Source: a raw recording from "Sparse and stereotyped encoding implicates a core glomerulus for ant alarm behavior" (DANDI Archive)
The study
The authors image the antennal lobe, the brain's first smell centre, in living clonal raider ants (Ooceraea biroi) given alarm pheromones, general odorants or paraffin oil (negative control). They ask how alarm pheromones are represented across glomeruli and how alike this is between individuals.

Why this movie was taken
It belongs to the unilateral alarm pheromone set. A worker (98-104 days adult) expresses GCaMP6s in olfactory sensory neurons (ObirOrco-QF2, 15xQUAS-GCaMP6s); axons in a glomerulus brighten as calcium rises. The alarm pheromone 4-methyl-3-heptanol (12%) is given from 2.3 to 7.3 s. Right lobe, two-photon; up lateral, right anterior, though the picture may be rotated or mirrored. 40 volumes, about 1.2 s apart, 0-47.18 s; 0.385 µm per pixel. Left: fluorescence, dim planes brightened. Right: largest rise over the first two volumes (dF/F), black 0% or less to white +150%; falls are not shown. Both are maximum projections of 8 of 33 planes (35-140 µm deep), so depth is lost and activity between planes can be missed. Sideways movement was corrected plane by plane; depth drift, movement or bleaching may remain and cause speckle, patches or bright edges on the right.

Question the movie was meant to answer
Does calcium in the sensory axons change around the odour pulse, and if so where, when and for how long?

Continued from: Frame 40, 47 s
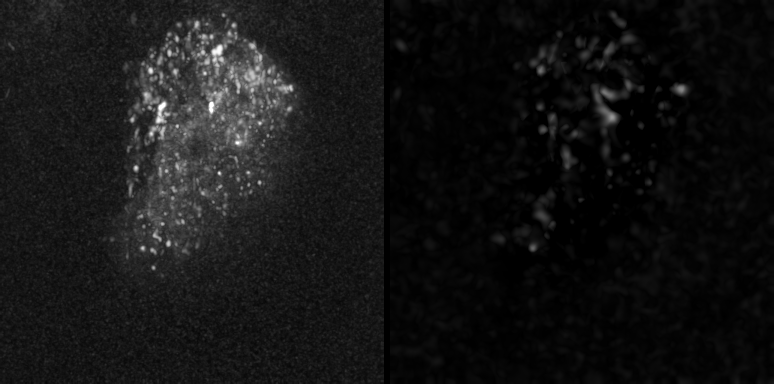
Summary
Olfactory sensory neurons carry odour information from the antenna to the antennal lobe, where axons sharing a receptor are thought to converge on one glomerulus. Spikes let calcium into their terminals, so GCaMP6s reports the lobe's input. At 0-2 s the terminals were at rest, with a bright ring and edge cluster. During the odour (2.3-7.3 s) no lobe-wide rise appeared. Two small sites by the edge cluster rose to about +90-100% by 4 s, were still high at 8 s and had fallen to about +50% by 15 s, but the lower one brightened again at 17 s. A third spot near the lower margin rose at 5 s and then flickered on and off to the end. From about 4 s structures changed shape, and later patches repeatedly vanished and returned within single volumes while landmarks sharpened or blurred. This suggests that the lobe shifted, tilted or deformed. At 22 s and, less completely, at 45 s, with the large ring's outline clearer, most rises collapsed, probably because the lobe neared its starting depth. The strongest rises came at 36-42 s, about 30 s after the odour, and do not look like pulse-locked input.

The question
This movie answers the question only partly. It shows no large, widespread calcium rise around the pulse in the sampled planes. At most, the sensory axons at two small sites by the edge cluster, and perhaps the lower-margin spot, responded from about 4-5 s (see 4, 5, 8 and 10 s). I cannot call this an odour response: the inner site came and went, the lower one revived at 17 s and was bright at 30 s, the lower-margin spot did not decay, and all share the volume with moving tissue. Other recordings agree. In a second 12% trial of this ant, the matching edge-cluster site rose mainly after the pulse and peaked near 22 s; in a 0.75% trial it jumped in the first volume after the valve opened, with rises across the lobe. Paraffin oil in another ant also gave brief lobe-wide rises as its tissue shifted. Weak input, or input between planes, remains possible; in related work only a few of about 500 glomeruli respond to these pheromones (PMC11265976).

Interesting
1. The large ring has a bright rim and dark core, with a thin arch below it, seen from 0 s and at most later times. Sensory axons may end mainly in a glomerulus's rim, leaving the core to other neurons. I am moderately confident of the shape, less of its meaning. Dense stacks with synaptic and projection-neuron labels would test it. The ring also lost about a third of its brightness, a fifth of it by 8 s, while the lobe lost about a seventh. The same ring faded in two other trials of this ant, at either dose, so drift or bleaching is likelier than an odour-driven fall in calcium; a calcium-insensitive marker would tell.

2. The edge cluster is bright before odour. Its axons may be denser, express more GCaMP6s or fire spontaneously. I am unsure which; a co-expressed calcium-insensitive protein, with antennal silencing, would separate these. The dark area it borders could be a trachea or unlabelled neuropil; a structural stain would tell.

3. The lobe's repeated, partly reversible movement may come from haemolymph pumping or muscle contraction, perhaps changing with alarm. I am fairly confident of movement, but not of its cause or any link to odour, and I found no convincing regular rhythm. Filming the body during odour and paraffin oil trials, with a structural marker in the lobe, would test this.

